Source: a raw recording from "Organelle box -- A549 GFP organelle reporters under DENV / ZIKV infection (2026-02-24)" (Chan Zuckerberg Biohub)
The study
Live A549 human lung adenocarcinoma cells, each well carrying one GFP-tagged organelle marker, were imaged in 3D every 6 h on a spinning-disk confocal: two uninfected replicate wells, one dengue-infected and one Zika-infected well per marker. For this marker there are 9 Zika, 9 dengue and 17 uninfected fields.

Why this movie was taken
It is one field of the Zika-infected well D3, in a collection made to compare organelles with and without infection; it was not chosen for what it shows. Left grey panel: GFP-tagged VPS35 (retromer / endosomes), a maximum projection that may not span the cells' whole depth, gamma 0.7, fixed contrast; the brightest parts can saturate. Right: label-free phase of the same field, one plane, reconstructed from brightfield. 0.352 µm per pixel. Four frames, at 0, 6, 12 and 18 h after the first; filming began a few hours after virus was added, exact delay and dose not given. No channel reports which cells are infected. Cells can move, divide or detach unseen between frames. No correction for bleaching, drift or focus. Fields of a well may overlap and are not independent replicates.

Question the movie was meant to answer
Do the VPS35 signal and the cells' appearance change over 18 h in a Zika-exposed well, and if so, how?

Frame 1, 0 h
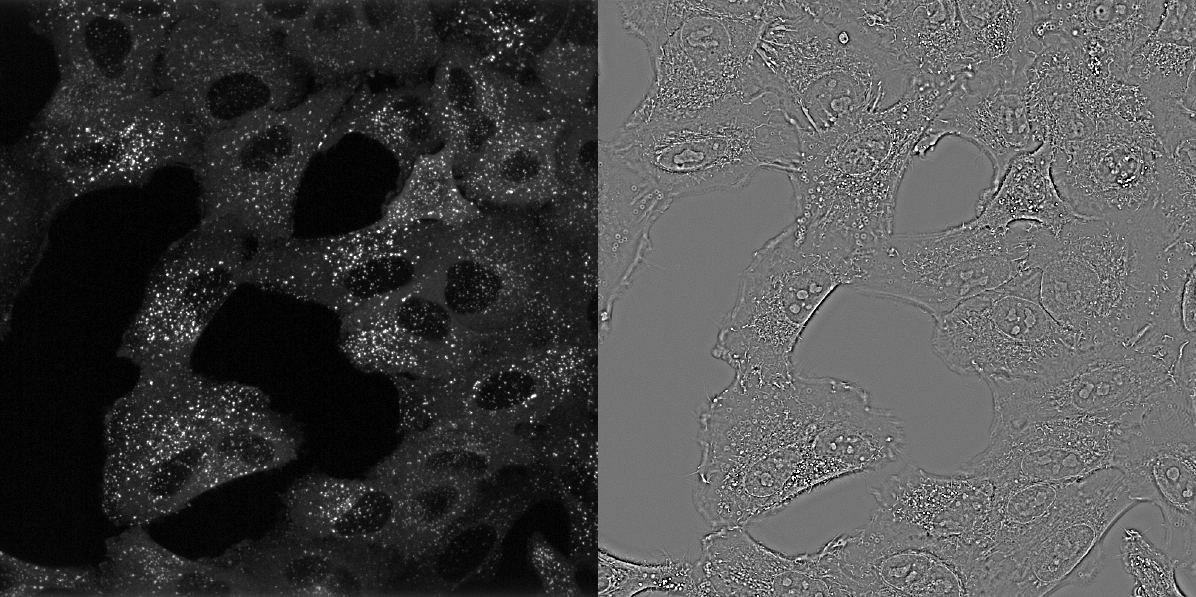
These A549 lung epithelial cells sort endosomal cargo with retromer, whose core subunit VPS35 carries the GFP. VPS35 cycles between the cytosol and endosome membranes, where retromer helps send receptors and transporters back to the Golgi or plasma membrane instead of on to lysosomes. The puncta therefore report retromer-coated endosomes, and the haze between them probably the unbound cytosolic pool. Zika virus, known from other work to enter through endosomes and replicate on remodelled ER, could disturb this traffic directly or through general cell stress; the experiment asks whether VPS35 distribution and cell health change.

At this first time point, hours after virus was added, retromer looks normally deployed: discrete puncta fill the cytoplasm, crowding beside the nucleus in several cells, as expected where endosomes gather near the microtubule-organising centre, and scattering more evenly in others. Nuclei exclude the haze; puncta over them probably lie above or below, merged by projection. Cells differ in punctum brightness and density, which may reflect expression or endosome load and cannot identify infection. The cells form a spread, incomplete sheet with cell-free gaps, and phase shows flat bodies, intact nuclei with clear nucleoli and thin, ruffled free edges, with no widespread rounding. Entry may already be over, but nothing here shows it.

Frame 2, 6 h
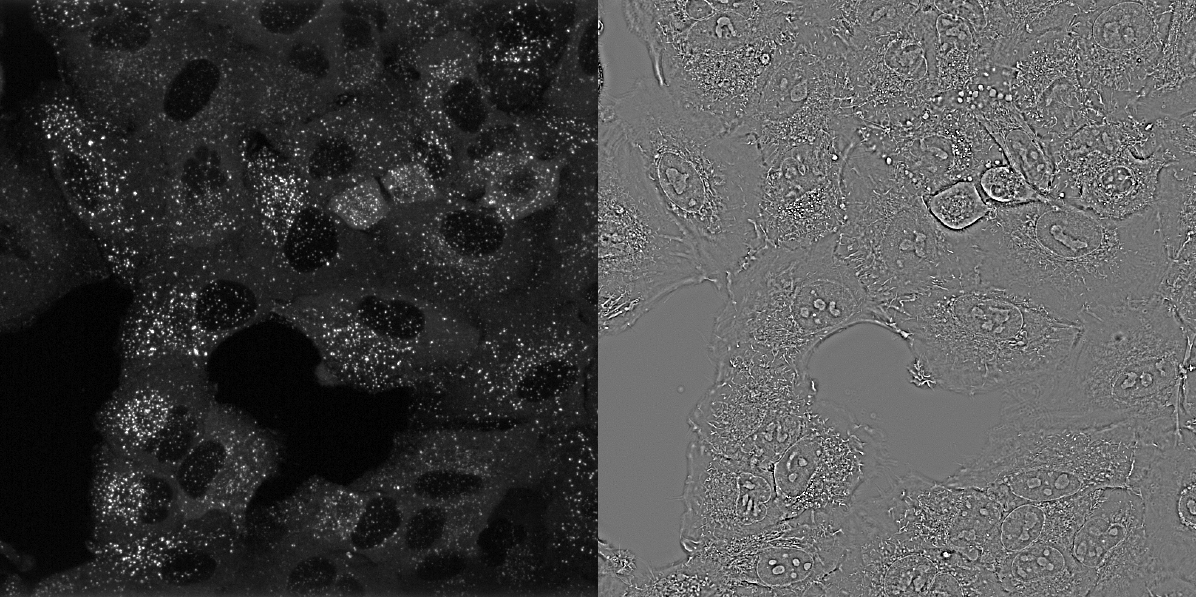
The cells have spread and moved into free space while keeping retromer on endosomes. The enclosed upper gap is now covered, the large open area on the left has shrunk, and uncovered area in the field has fallen from about 10,400 to 5,600 µm², although a smaller central gap remains. With 6 h between frames, migration, spreading and division cannot be fully separated, and most cells are hard to match.

VPS35 is still in discrete puncta, with no general loss into the cytosolic haze. Several cells, notably at the lower left, gather them into a dense patch beside the nucleus, probably around the microtubule-organising centre. Similar patches existed at 0 h, so this need not be a viral effect.

One cell has probably divided. At 0 h a compact, star-shaped cell bordering the upper gap stood out by fine puncta and a haze about twice the field's typical level; near its place now lie two small, sharply bordered neighbours with the same fine puncta and about three times the typical haze. Their pairing, similar size and shared haze fit daughters of that cell, whose rounded, thicker cytoplasm would add to the haze. Mitosis itself was not seen, and stress-induced rounding of two cells remains possible. Most other cells stay flat with intact nuclei, so there is no widespread cytopathic change yet.

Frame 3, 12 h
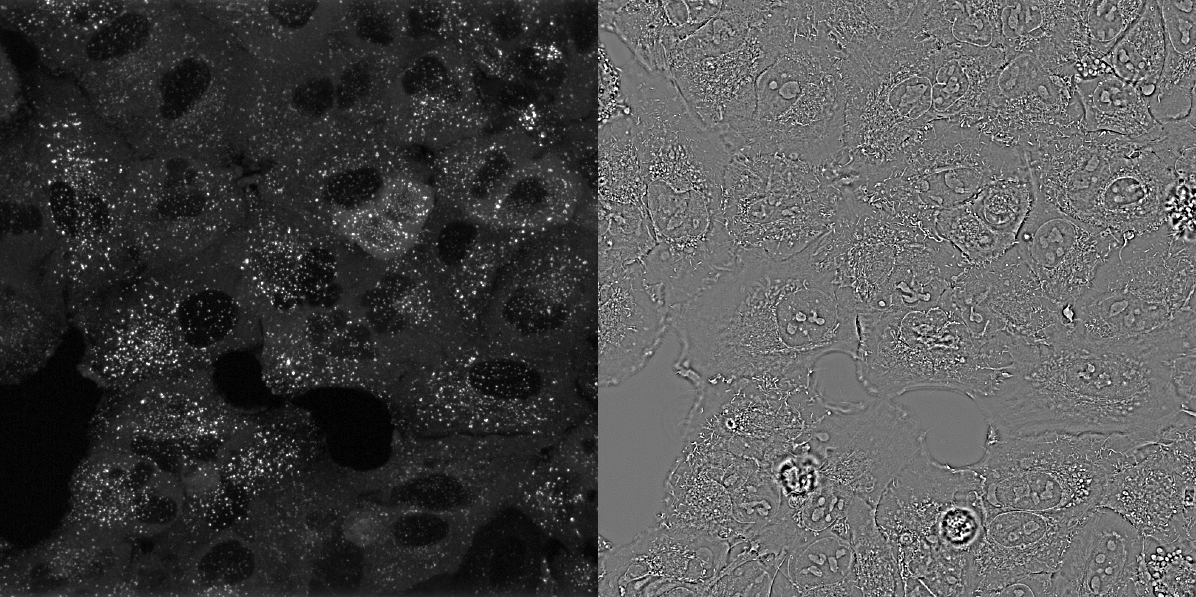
The sheet keeps closing its gaps while VPS35 stays on endosomes. Cells have advanced from both sides of the central gap until they nearly meet, pinching it into two rounded spaces, and the open area on the left has shrunk again. Spread, motile cells still dominate, with dense VPS35 puncta beside several nuclei and no general shift into the cytosol.

The compact pair now looks flatter and less sharply bordered and covers more ground, though its haze remains strong. This respreading favours recent daughters over stress-rounded cells.

A second cell, near the upper right, has probably divided since 6 h. There, one large cell with unusually weak haze, coarse bright puncta and a nucleus about 22 by 17 µm has given way to two adjoining, sharply outlined cells with the same weak haze, each with a nucleus of roughly half that area. Each holds a coarse VPS35 clump, so both probably inherited a share of the clustered or enlarged endosomes already seen at 6 h.

New small, round, granular bodies, about 12 µm across, sit on or among the flat cells. Two in the lower half coincide with dim, diffuse VPS35 and few puncta, so they are probably dying cells or large fragments, perhaps partly outside the projected depth. They could have drifted in, and an uninfected field of this experiment shows a similar body at the same time, so they cannot be assigned to Zika.

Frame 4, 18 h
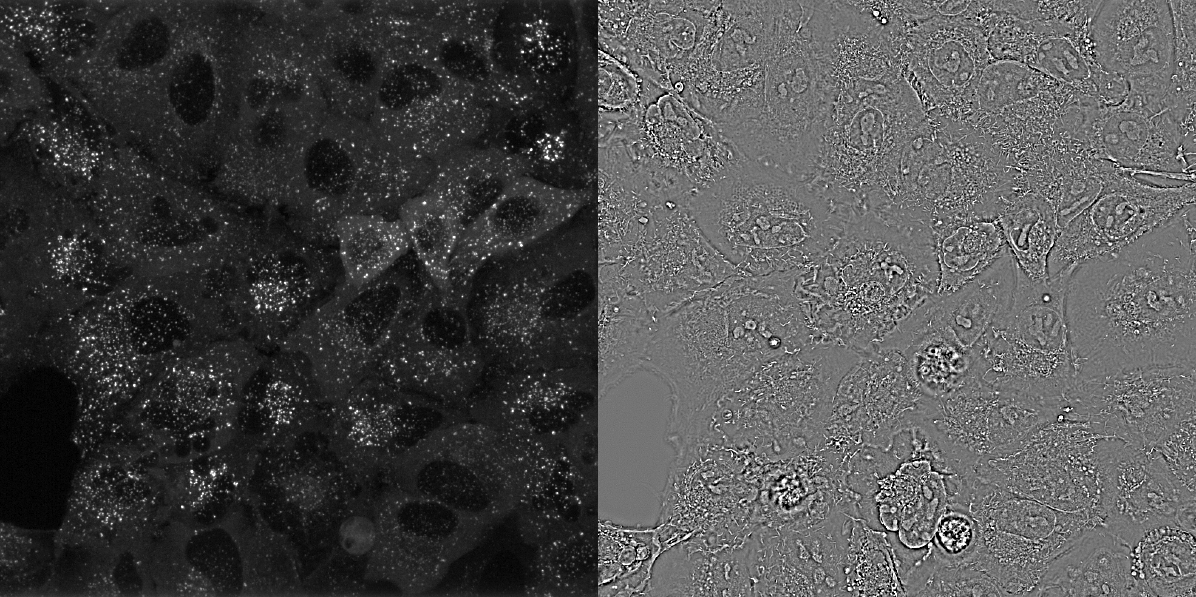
The epithelial sheet has closed the central gap, and the left gap has shrunk further, so the population remains motile. The compact pair has separated into two angular, flattened cells touching at a narrow contact, strengthening the view that they are living, probably daughters. The two low-haze cells near the upper right have also moved apart, their nuclei from about 14 to 30 µm, each keeping its coarse VPS35 clump beside the nucleus, as expected of spreading daughters.

Retromer stays on endosomes, and several cells near the closed gap hold their VPS35 puncta in tight patches beside or partly wrapped by the nucleus, probably around the microtubule-organising centre. This is local: across the field, dense patches hold about 39% of the punctate signal, within the 33–41% of the earlier frames. In other work Zika gathers its replication sites at the microtubule-organising centre, including in A549 cells by about a day (PMC8699624, PMC13288479), which could draw endosomes in. However, uninfected cells in this experiment show equally tight patches beside indented nuclei at 18 h, so the pattern does not require infection.

One round, dimly VPS35-positive body has stayed put, as expected of an attached dead cell or fragment. Beside it, a cell with a sharply scalloped outline holds only fine puncta in a weak haze and looks contracted, perhaps early in death. Other granular bodies and a few contracted-looking cells suggest local stress or death, not widespread cytopathic change, and an infection marker would be needed to link any of them to Zika.

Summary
Retromer, marked by GFP-VPS35, coats endosomes and helps return selected receptors and transporters to the Golgi or plasma membrane; the diffuse haze is probably its cytosolic pool. Throughout the movie the A549 cells keep VPS35 on discrete puncta while the population spreads and moves into free space. Cells cover the upper gap by 6 h, pinch the central gap by 12 h and close it by 18 h; the left gap shrinks but stays open, and uncovered area falls from about 10,400 to 1,200 µm². In every frame some cells scatter their endosomes and others crowd them beside the nucleus, probably at the microtubule-organising centre. Two cells probably divide, though mitosis was not caught: a hazy star-shaped cell gives a compact pair by 6 h, which flattens and separates by 18 h, and a weak-haze cell with coarse puncta gives two similar cells by 12 h, which then move apart. Round granular bodies appear by 12 h, and a few contracted-looking cells by 18 h, suggesting local death or stress in a largely intact sheet.

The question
The movie answers partly. VPS35 distribution shows no clear field-wide change: retromer remains on puncta, dense patches hold 33–41% of the punctate signal without a trend, and typical haze is steady. Punctum density falls slightly, from 7.1 to 6.3 per 100 µm², a small change given uncorrected bleaching and focus. Tight perinuclear patches near the closed gap at 18 h are a local impression. Cell appearance changes mainly through gap closure (0–18 h), plus round bodies at 12 and 18 h and contracted-looking cells at 18 h, without widespread cytopathic change. Three uninfected fields of the same experiment also fill their gaps and show dense perinuclear patches, and some contain granular bodies, so nothing seen here is evidently specific to Zika. A subtle effect cannot be excluded: infected cells are unmarked, few fields were compared, and fields of one well are not independent.

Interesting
1. Some cells by the closed gap hold retromer endosomes tightly at the nucleus. Zika gathers replication sites at the microtubule-organising centre in A549 cells (PMC13288479) and could draw endosomes there, but uninfected cells show equally tight patches, so crowding, migration or cell-cycle stage may suffice. The pattern is moderately certain in single cells, the cause unknown. Measure punctum-to-nucleus distance against local density in infected and uninfected wells, then stain for viral envelope, double-stranded RNA and γ-tubulin.

2. The probable hazy daughters keep two to three times the field's typical VPS35 haze after flattening, and their probable mother was already hazy when spread. Thickness alone may not explain it; the lineage may share high expression or a large unbound pool. Confidence is moderate for persistence, low for the cause. Track divisions every few minutes, measure cell volume and test VPS35 mobility by photobleaching.

3. The low-haze cell near the upper right appears to pass its coarse VPS35 clumps to both daughters, each of which keeps the clumps and weak haze at 12 and 18 h. The endosomes could be enlarged or tethered, with relatively little unbound VPS35, in a state inherited through division. Confidence is moderate for the lineage, since nuclear size halves and haze matches, and low for the cause. Track continuously, then stain for EEA1 and LAMP1 and examine by electron microscopy.

